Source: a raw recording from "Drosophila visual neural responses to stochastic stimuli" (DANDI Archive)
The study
The authors alter ion channel expression in single cell types of the fly's motion-detection circuit and ask how the timing of excitatory and inhibitory inputs relates to the speed tuning of the direction-selective T4 (light edges) and T5 (dark edges) cells. Mi1 is one of the excitatory inputs to T4.

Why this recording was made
It is one of many, not selected for what it shows. Going by its label (T4T5_GC6f_Mi1), it is a genetic control: Mi1 driver without channel manipulation. The optic lobe of a living female fly is imaged (930 nm excitation); T4 and T5 express GCaMP6f, brighter when calcium rises. Left panel: fluorescence at fixed contrast. Right panel: dF/F against each pixel's 25th percentile in this clip, from -67.3% (black) to +498.3% (white), dim pixels damped. The clip covers 0 to 59.69 s, 195 frames, each averaging 4 raw frames (first 780 of 11199), assuming 13 Hz. Smoothed by 1 px; scale not recorded; orientation may be rotated or mirrored. Visual stimuli were used in the session, but what was shown during this clip is not stored. Horizontal stripes or uniform flicker are probably stray stimulus light. Stored frames appear already motion-corrected, which can leave black margins and jumps; bleaching is uncorrected.
Question for this movie: does T4/T5 fluorescence change during this minute, and if so where and when, as distinct from noise, movement or stray light?

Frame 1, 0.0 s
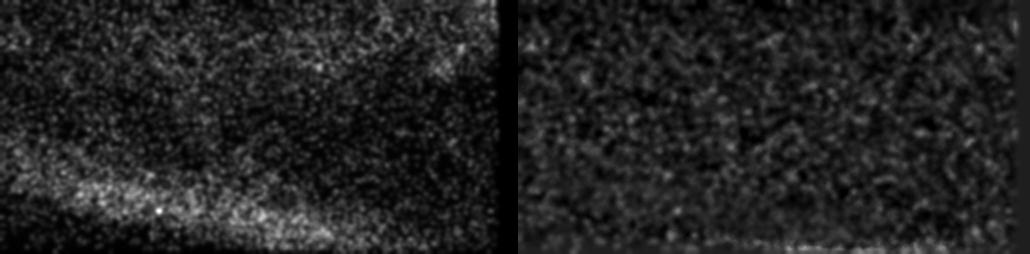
T4 and T5 neurons are the first direction-selective cells in the fly's motion pathway. T4 dendrites in medulla layer 10 compare inputs from neighbouring columns, including excitation from Mi1, for moving light edges; T5 dendrites in lobula layer 1 do the same for dark edges. Both send axons to four lobula plate layers, one per preferred direction (PMC5582866). When excitation and inhibition arrive in the right order, the cell depolarises, voltage-gated channels admit calcium and GCaMP6f brightens, over tenths of a second. Mi1 is unmanipulated in this control, so the fly should show normal input timing.

At this moment the T4/T5 population shows no distinct calcium response. Its processes form a dense oblique band of neuropil and a fainter, more diffuse region on the opposite side of a dim gap. The band is probably the T4 dendrites of medulla layer 10 and the fainter region lobula plate. T4 fibres cross the second chiasm between those two neuropils (PMC6797552), and another fly of this genotype shows a similar band, gap and terminal layers. The band's brightness reflects how much indicator-filled membrane is packed there as well as resting calcium, and in dF/F it does not stand out. The single brightest spot within it is too small and isolated to call an active terminal. The bright dF/F strip lies along the image border, beyond most of the band, so motion correction is likelier than neural activity.

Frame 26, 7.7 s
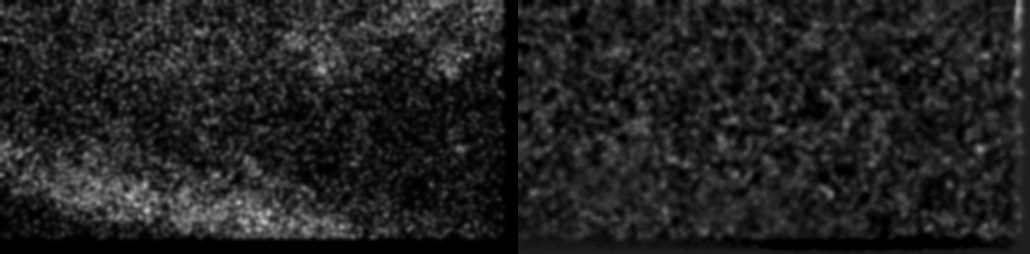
A cluster of T4/T5 processes across the gap, probably axon terminals in the lobula plate, gives a brief calcium response at the start and then falls quiet. The patch nearer the middle nearly doubles in brightness by 0.6 s, is still about 65% up at 0.9 s and 40% up at 1.2 s, and is close to its resting level after about 2 s. A weaker rise spreads through the neighbouring processes. The patch toward the corner does not change with it, so a change of focus or position explains this poorly, although the image does shift slightly. The fast rise and decay suit GCaMP6f after a short drive. Other flies of this genotype are also active in the first second or two of their recordings, so the start of the visual display is a plausible cause.

The dense band, probably the T4 dendrites, hardly joins in. From about 2 s to 7.7 s both regions stay near baseline, with no response that persists above noise. The earlier border strip vanishes as a black margin replaces it, which supports a motion-correction origin; the bright strip along the side edge is probably the same kind of artefact.

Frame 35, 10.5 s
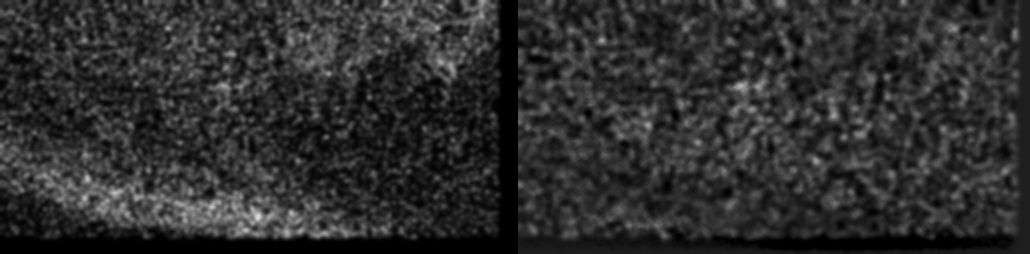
The T4/T5 population is mostly quiet, and the main change is a uniform background light that starts to rise at about 9.2 s, probably stray light from the visual display. Until then the dense band and the two patches hold their places and flicker without a sustained rise. By 10.5 s fluorescence has risen by a similar absolute amount over the gap and the nearly unlabelled corner beyond the band. The dim tissue therefore gains most in dF/F, while the bright band hardly shows it. Calcium would follow the labelled arbors, and the arbors are nearly still, so neither activity nor movement explains the veil.

The background starts to climb at nearly the same time in another fly of this genotype, as expected if the display is brightening. Superimposed on it, the middle of the band gains a further 20 to 30% at about 9.5 to 10.5 s, most at 10.2 s. This could be a small T4 dendritic calcium rise, but it is brief and close to the noise.

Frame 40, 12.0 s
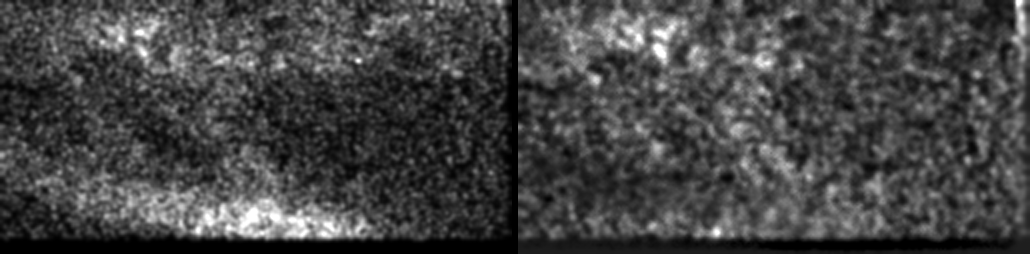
T4/T5 cells give a strong calcium response here, with T4 dendrites, crossing neurites and lobula plate terminals probably lighting up together. The background light keeps rising. At 11.7 s an oblique neurite across the gap rises in dF/F, leading to the far part of the dense band, where fluorescence is already about half above its resting level. By 12.0 s that stretch of the band has doubled, and patches across the gap, away from the two earlier ones, have doubled as well. A fibre joining two active arbors fits T4 axons, which run from medulla layer 10 through the chiasm to the lobula plate (PMC6797552).

The arbors and the frame edge also jump together by about 2% of the field's width, which suggests a registration shift. A shift of that size would redistribute brightness along the band by only a few percent, not double it, and could not raise both arbor layers at once. A change of depth cannot be excluded from one plane, but in other flies of this genotype the same kinds of layer respond within a couple of seconds of this moment. Shared stimulus drive is therefore likelier than movement; a light edge is a guess, since the display's light is increasing.

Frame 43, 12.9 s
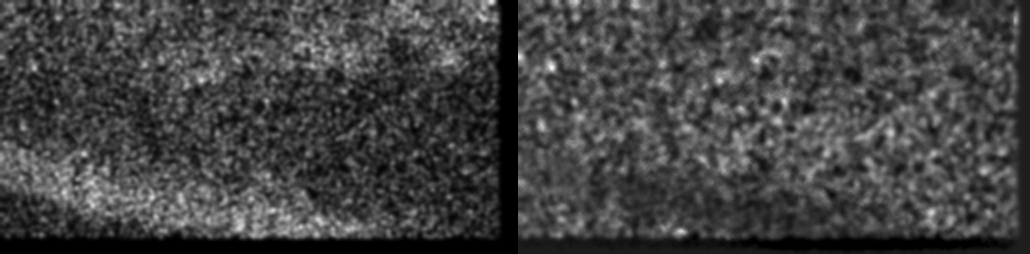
The T4/T5 calcium response travels along the band and then decays. At 12.0 s the active dendrites lay toward the band's far end. By 12.3 s the activity extends back along most of the band, and by 12.6 s it is strongest at the opposite, upper end, where it fades by 12.9 s. Neighbouring retinotopic columns driven in turn by something moving across the visual field would produce this order. Across the gap, the probable lobula plate terminals stay at twice their resting level at 12.3 s, in a shifted arrangement, and fall to about 1.5 times by 12.6 s and 1.2 times by 12.9 s. Thin oblique neurites crossing the gap light up with them, as expected of fibres joining the two arbors.

The image shift declines over the same frames, so part of the rearrangement is registration. It moves the whole field by a few percent at most, however, whereas the activity crosses most of the band. The background light is still rising, which lowers the band's contrast in dF/F without any fall in calcium.

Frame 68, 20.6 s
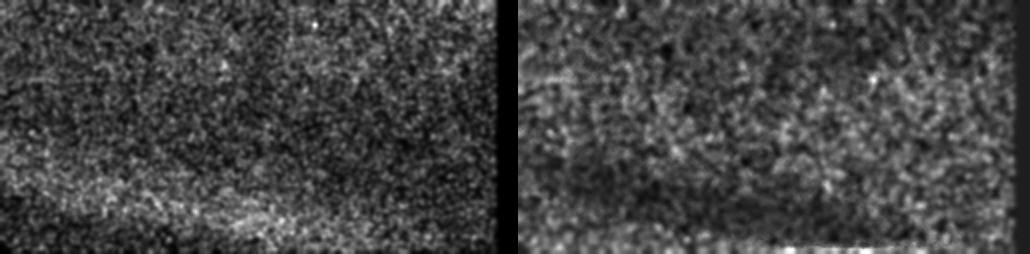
The probable lobula plate terminals give a second, smaller calcium rise at 13.5 to 14.2 s, and the T4/T5 population then stays near baseline. Compact spots across the gap roughly double locally over two or three frames and weaken gradually by about 15 s, while the dense band does not rise with them. A slight image shift accompanies the start, but it cannot add the extra signal. The spots probably belong to another group of axon terminals; their subtype is unknown.

The uniform background light reaches a plateau by about 14 s and holds to 20.6 s. It adds a similar amount of light to the band, the gap and the nearly unlabelled corner, so the patches lose contrast and the band looks dark in dF/F. This is the arithmetic of adding the same light to a bright and a dim baseline. It is not inhibition, falling calcium or defocus, and the arbors stay in place. After 15 s small bright spots change place without persisting at any arbor, so steady light with no apparent change on the display leaves these cells quiet. The bright strip along the lower border is an edge artefact, appearing as the black margin there shrinks away.

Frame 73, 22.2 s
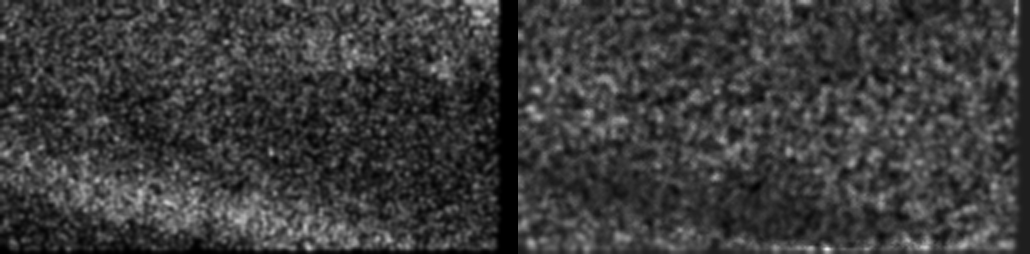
The T4/T5 arbors remain at baseline while the uniform background light begins to fall, from about 21 s. By 22.2 s roughly a third of it has gone, by a similar amount over the dense band, the gap and the nearly unlabelled corner. Removing this veil makes the gap darker, sharpens the band's edges and restores contrast to the two patches across the gap and to the labelled processes in the corner. The arbors have not moved by more than a pixel or so, so a return of position or focus is not needed.

None of the arbors rises in dF/F. The diffuse dF/F over weakly labelled tissue falls most because the same loss of light is largest relative to a dim baseline. The decline is gradual, over seconds, unlike a calcium transient, and a visual display growing darker is the likeliest source. Dimming by itself has not yet drawn a visible response from these cells.

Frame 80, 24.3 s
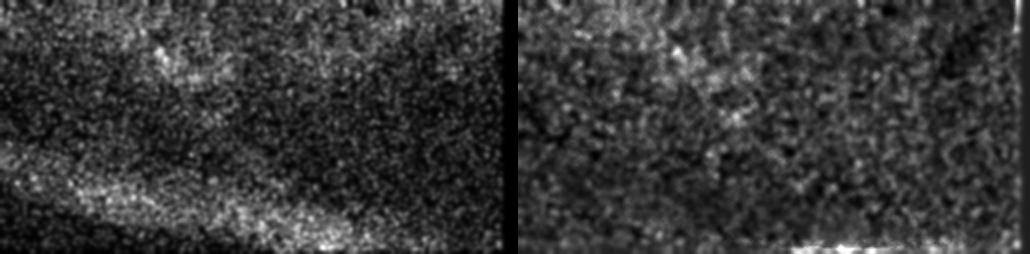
The probable lobula plate terminals of T4/T5 cells give a calcium response at 24.0 to 24.3 s while the background light is falling. Until 23.4 s the arbors hold near baseline. At 23.7 s a small dF/F rise appears at the edge of the gap, and by 24.0 s patches farther from the dense band are active, with the region about 70% above rest at 24.0 and 24.3 s. Most of the band stays at rest; only its far end brightens, close to the image border.

Activity in terminals without the main part of the T4 dendrites points to T5, which responds to dark edges and shares the lobula plate with T4 (PMC5582866). In another fly of this genotype the corresponding layer of terminals also responds as the light falls at this time, while its medulla band stays silent. A dark edge crossing the view is therefore a reasonable guess.

The image and its side margin shift together slightly, which suggests registration, but such a shift would not add signal on this scale. The far end of the band cannot be read as safely, because the border strip strengthens there.

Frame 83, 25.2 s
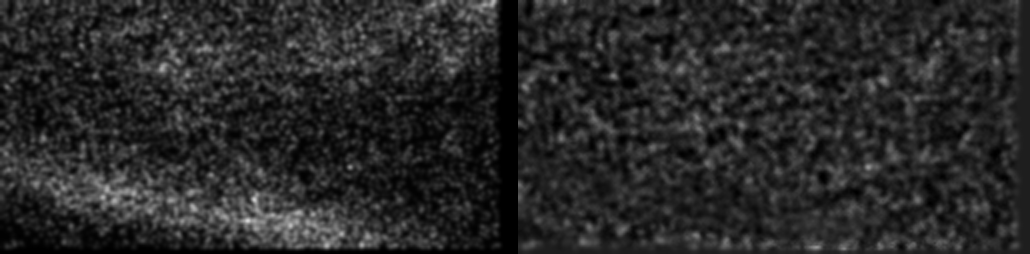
The probable lobula plate terminals lose their calcium signal, ending a response that lasted about a second. The region falls from about 75% above rest at 24.3 s to 40% at 24.6 s, 15% at 24.9 s and 10% at 25.2 s, with the spots fading where they stood. This smooth decay over a few tenths of a second suits GCaMP6f clearing after brief drive. The small image shift subsides over the same frames, so some change in the patches' outlines is probably registration, but it is too small to account for the lost signal.

The far end of the dense band stays modestly bright to 25.2 s, outlasting the terminals; this may be a weak dendritic signal or an effect of the nearby border. The uniform background light continues to fall, and most of it has gone by 25.2 s, so dF/F approaches baseline throughout. The response came partway through this dimming and ended before the light stopped falling. The cells therefore answered a local event in it, such as a dark edge passing their receptive fields, rather than the overall light level.

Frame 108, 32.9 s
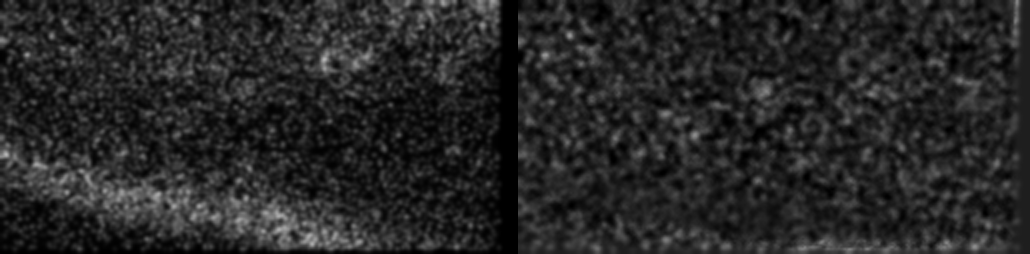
The T4/T5 population stays near baseline for these 7.7 s, with no calcium response following its arbor layers. The dense band holds its oblique course. The mild diffuse dF/F elevation left at 25.2 s is gone by about 26.5 s, as the last of the stray background light fades, and the gap is at its darkest afterwards. The background only starts to return at the very end, at about 32.6 s. These cells are thus as quiet in steady darkness as they were in steady light, as expected of motion detectors.

Across the gap, the patch nearer the middle tightens by 30.5 s into a compact, roughly ring-like profile that is clear again at 32.9 s. Its overall brightness does not change, so a small change of focus or noise is likelier than activation. The dim centre might be a cell body with indicator excluded from its nucleus, or a gap among neurites; I cannot tell which.

At 32.9 s a small dF/F spot appears over a faint patch near the gap, but a single frame cannot separate local calcium from noise.

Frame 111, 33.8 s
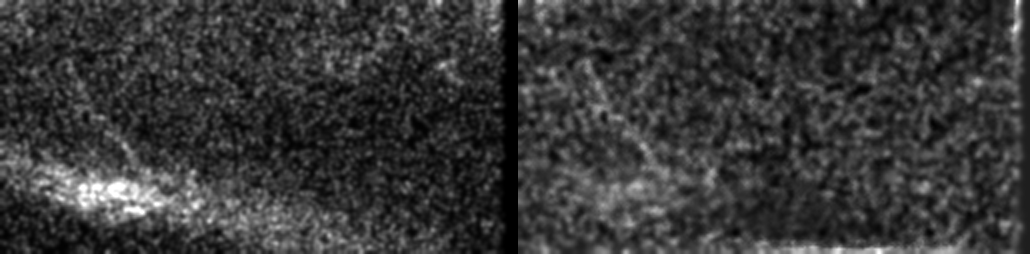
Calcium rises sharply in a stretch of the T4/T5 band, probably T4 dendrites in medulla layer 10, as the uniform background light climbs again. The rise begins at the band's upper end at 33.5 s, where fluorescence gains about 60%. By 33.8 s the active stretch has moved slightly farther along and more than doubled, while the far part of the band stays at rest. A thin neurite lights up across the gap and meets the band near the active stretch, as calcium filling the fibre of an active T4 cell would appear. The probable lobula plate terminals have not yet responded. The dF/F spot seen near the gap at 32.9 s does not persist, so it was probably noise.

The border strip strengthens and the image and side margin shift together by a pixel or two. Such a shift cannot double one part of the band and spare the rest. Depth movement cannot be excluded from one plane, but T4/T5 arbors in other flies of this genotype respond at the same time in their recordings, so visual drive is much likelier. The increasing light suggests a light edge, which T4 detects; that remains a guess.

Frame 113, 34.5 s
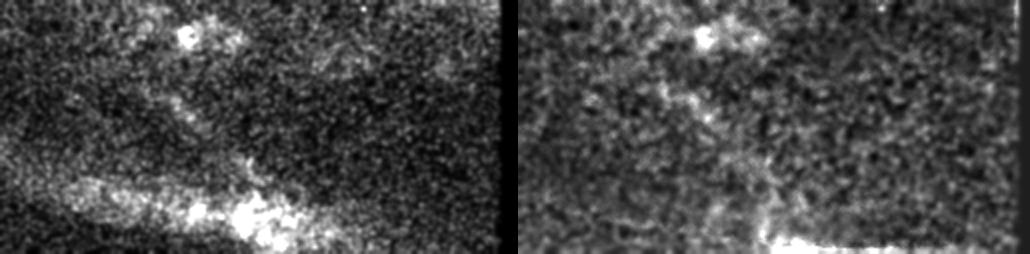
A wave of calcium travels along the T4/T5 band, as successive retinotopic columns would produce when driven in turn by something moving across the visual field. The active stretch broadens along the band by 34.2 s, nearly three times its resting brightness at its strongest, and by 34.5 s its earlier part has dimmed while the arbors farther along peak. The centre of activity moves steadily away from the upper end, the reverse of the travel at 12.0 to 12.9 s, so the stimulus may have moved the opposite way. The oblique neurite signal first strengthens, then gives way to segments displaced in the same direction.

At 34.5 s a compact group of processes beyond the gap brightens, and the surrounding region doubles. These are probably lobula plate terminals of the co-active T4 cells, joined to the dendrites by the lit fibres.

Tissue movement does not explain this: the image shifts by only a pixel or two and the faint patches across the gap stay nearly in place while the wave crosses much of the band. The border artefact blurs dF/F only at the leading end. A moving light edge remains a guess without the stimulus record.

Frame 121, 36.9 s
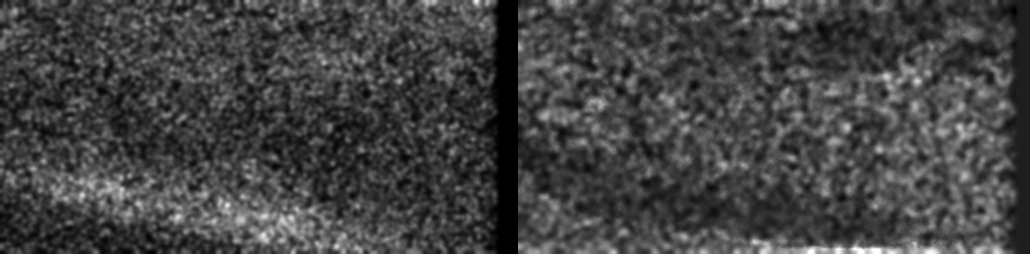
The T4/T5 calcium response decays here, ending the wave that had advanced along the band. At 34.8 s the brightest arbors fade where they were at 34.5 s, though still about twice their resting brightness, and the neurite and the terminals beyond the gap weaken with them. By 35.1 s little remains except a faint trace farther along the band, and by about 35.7 s the arbors are back at baseline. Decay within about a second, with the anatomy nearly still, suits GCaMP6f clearing after brief drive. Any further travel would have left the field, where the band meets the image border.

The arbors then stay at baseline while the uniform background light keeps rising, towards the level seen at 14 to 21 s. By 36.9 s it has added a similar amount of light to the band, the gap and the nearly unlabelled corner. The dF/F rise appears to spare the band only because the band's baseline is higher. The veil also washes out the faint patches near the corner. The response thus occupied a short part of a brightening lasting several seconds, which again fits a local moving edge better than overall luminance.

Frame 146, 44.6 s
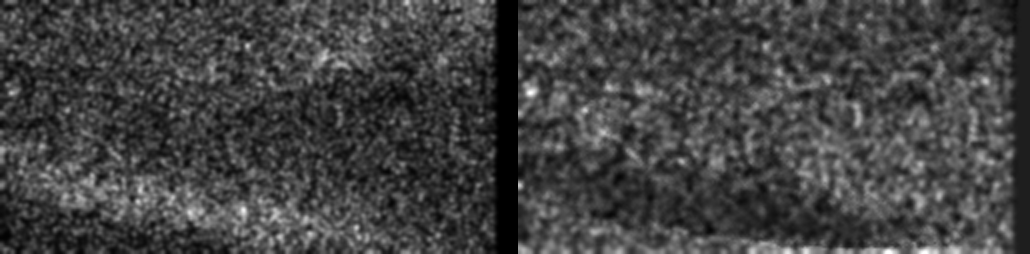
The T4/T5 population stays near baseline calcium, with no second response after the one that faded by about 35.7 s. The uniform background light sits on a plateau, adding a similar amount to the band, the gap and the nearly unlabelled corner. The dense band therefore looks dark in dF/F although its calcium has not fallen, and the gap looks brighter although little labelled membrane is there. As at 15 to 21 s, steady light leaves these motion detectors quiet. Isolated bright spots do not persist.

Across the gap, the patch nearer the middle regains slight definition at about 43.4 s, by no more than about 15%, too little to separate from focus or noise.

At 44.6 s several short, thin profiles appear in the gap, but fluorescence averaged over the gap and along the earlier neurite path does not rise, so they are probably noise seen through the background veil. Neurites did light up ahead of or with the band at 11.7 and 33.8 s, but in those cases the signal ran as a continuous line and stood clearly above the noise.

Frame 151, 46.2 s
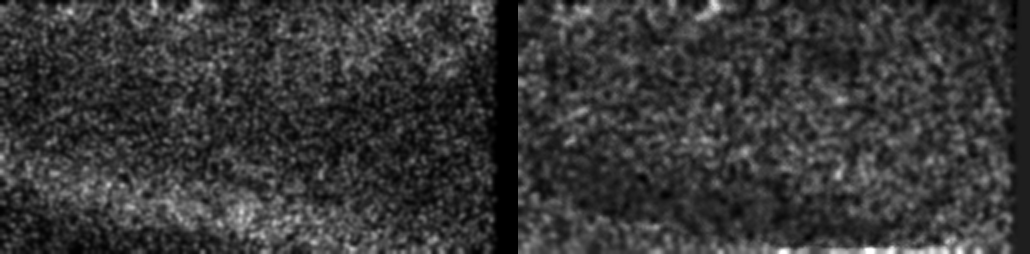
The T4/T5 population stays near baseline until about 45.8 s while the background light begins to fall, and a small response may start at the edge of the field at 46.2 s. The thin profiles in the gap are gone by 44.9 s, and no brightness advances along the dense band.

From about 45 s the uniform background falls by similar amounts over the band, the gap and the weakly labelled tissue. This darkens the gap and lowers the diffuse dF/F without any movement. It repeats the dimming that began at about 21 s, during which the probable lobula plate terminals responded.

At 46.2 s several compact spots brighten across the gap, far from the band at the field edge, and at least one stands out clearly in dF/F. They lie in or beside the region of probable lobula plate terminals, so they could be the first of these to respond, perhaps T5 terminals signalling a dark edge. The image shifts only slightly, so a large movement is unlikely. One frame cannot separate a local response from noise or a small depth change, and the region as a whole has hardly risen.

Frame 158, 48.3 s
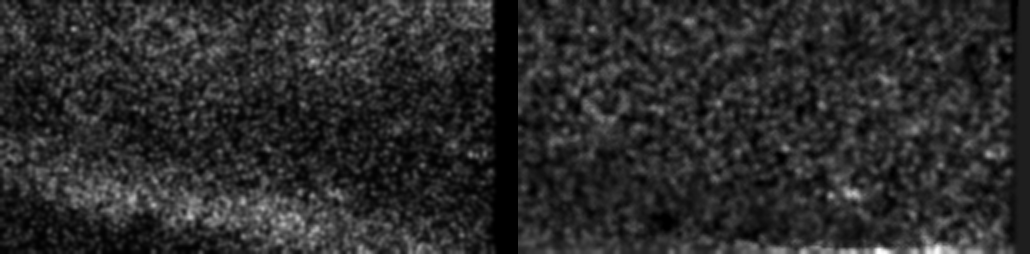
The probable lobula plate terminals give a clear, brief calcium response while the background light falls, much like the one at 24 s. The compact spots of 46.2 s grow into broader patches across the gap. Their region is about 55% above rest at 46.5 to 46.8 s, then 35% at 47.1 s, 20% at 47.4 s and near baseline by 47.7 s. Most of the dense band stays at rest, so T4 dendrites are not driven along their length as they were at 12 and 34 s. With the light falling, T5 terminals answering a dark edge are the likelier source. In another fly of this genotype the terminal layers also respond at this time while the medulla band stays silent.

The band's far end gains roughly a third, moving inward from the border between 46.5 and 47.4 s, and fades by about 48 s. It may be calcium in arbors partly outside the field, but the image border makes it uncertain. The image remains shifted by a pixel or two after the patches have faded, so registration does not explain them. A depth change would have to coincide with the same phase of the light by chance.

The dF/F spot beside the band at 48.3 s is no larger than flicker.

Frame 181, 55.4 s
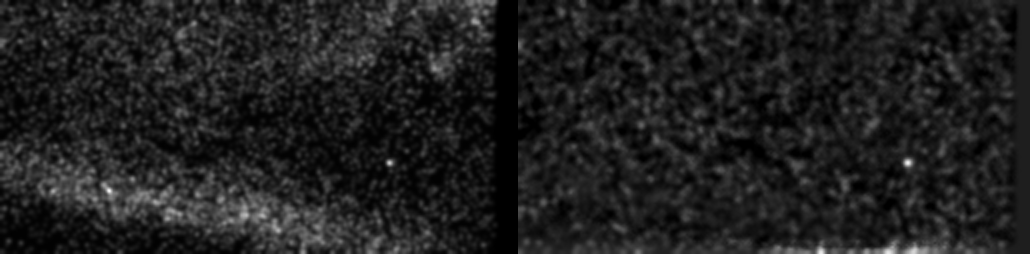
The T4/T5 population stays near baseline calcium over these 7 s. The last of the uniform background light fades by about 49.8 s, so the diffuse dF/F over weakly labelled tissue drops and stays low, as it did in the dark stretch from 26 to 32 s. The dense band keeps its course and resting brightness, with no stretch that lights up or advances as at 34 s, and the terminals across the gap do not respond. Steady darkness again leaves these motion detectors quiet. The spot beside the band at 48.3 s is gone by 49.5 s, which confirms it was flicker.

Across the gap, the small patch toward the corner is better defined at 55.4 s without a matching dF/F rise, so a slight change of focus is likelier than activation. The sharp point in the gap at that moment lasts one frame, is only about as wide as the smoothing and has no neurite or neighbouring arbor brightening with it. It is probably a detector or photon-noise event rather than an active terminal. Responses confined to a few faint processes could still be missed.

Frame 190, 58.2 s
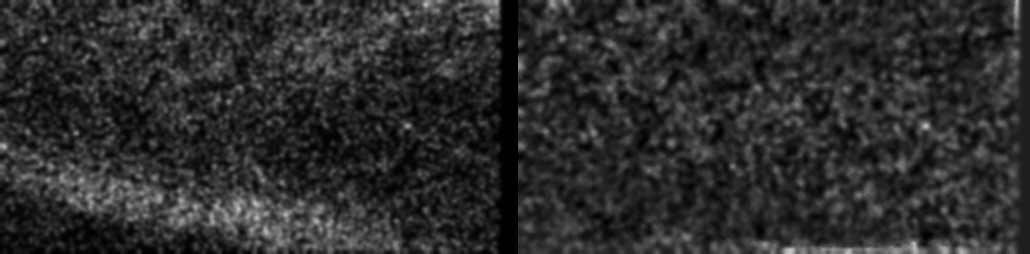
The T4/T5 population stays near baseline calcium, and the only late change is the uniform background light starting to rise again at about 57.2 s. The increase is similar in absolute terms over the band, the gap and the nearly unlabelled corner, so it shows in dF/F mainly where tissue is dim. The dense band keeps its resting brightness once this is allowed for, with no stretch lighting up or advancing as at 34 s. The sharp point in the gap is gone by 56.0 s, and similar isolated points appear elsewhere at 56.6 s without lasting, which supports the reading of detector or photon noise.

Across the gap, both patches are discernible at 57.2 s, but by 58.2 s the one toward the corner has lost definition, partly because the added light lowers contrast. The side margin narrows and its bright strip returns, so a small registration shift is also present.

The light previously began to rise at about 9.2 and 32.6 s, so the background repeats roughly every 23 to 25 s. Each earlier rise was followed within one to three seconds by a wave along the band; at 58.2 s no neurite or arbor has yet responded.

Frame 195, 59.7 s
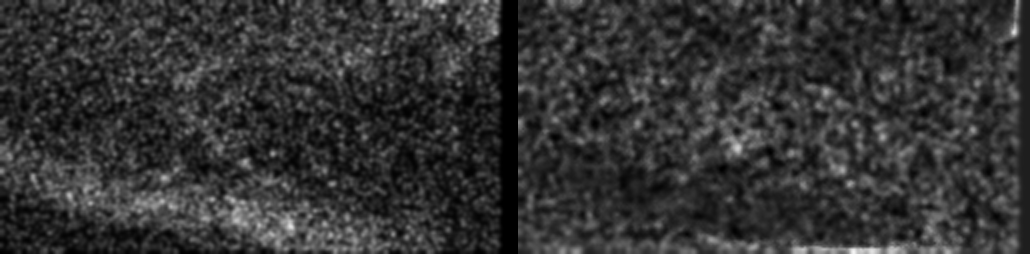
The T4/T5 population ends the clip without a clear calcium response, although the background light is rising as it did before the strong responses at 12 and 34 s. By 59.7 s the light has climbed about halfway to its earlier plateau, adding similar amounts over band and gap, which is why the bright band looks dark in dF/F and the patch nearer the middle loses definition. At 59.4 to 59.7 s a faint extra rise lies in the gap, perhaps along neurites leading toward the band, where an oblique neurite preceded the response at 11.7 s. It is close to the noise, and the clip stops before the band could follow. In another fly of this genotype the arbors are already responding at this time.

Over the minute, T4/T5 fluorescence changes in two ways. The stray light adds a slow, uniform rise and fall. On top of it come brief calcium responses: strong waves along the band with active terminals as the light rises, at 11.7 to 12.9 s and 33.5 to 35.1 s, and weaker responses, mainly of terminals, as it falls, near 24 and 46.5 s. Their fixed place in the light cycle, shared with other flies' recordings, points to stimulus drive rather than movement. The exact stimuli remain unknown.

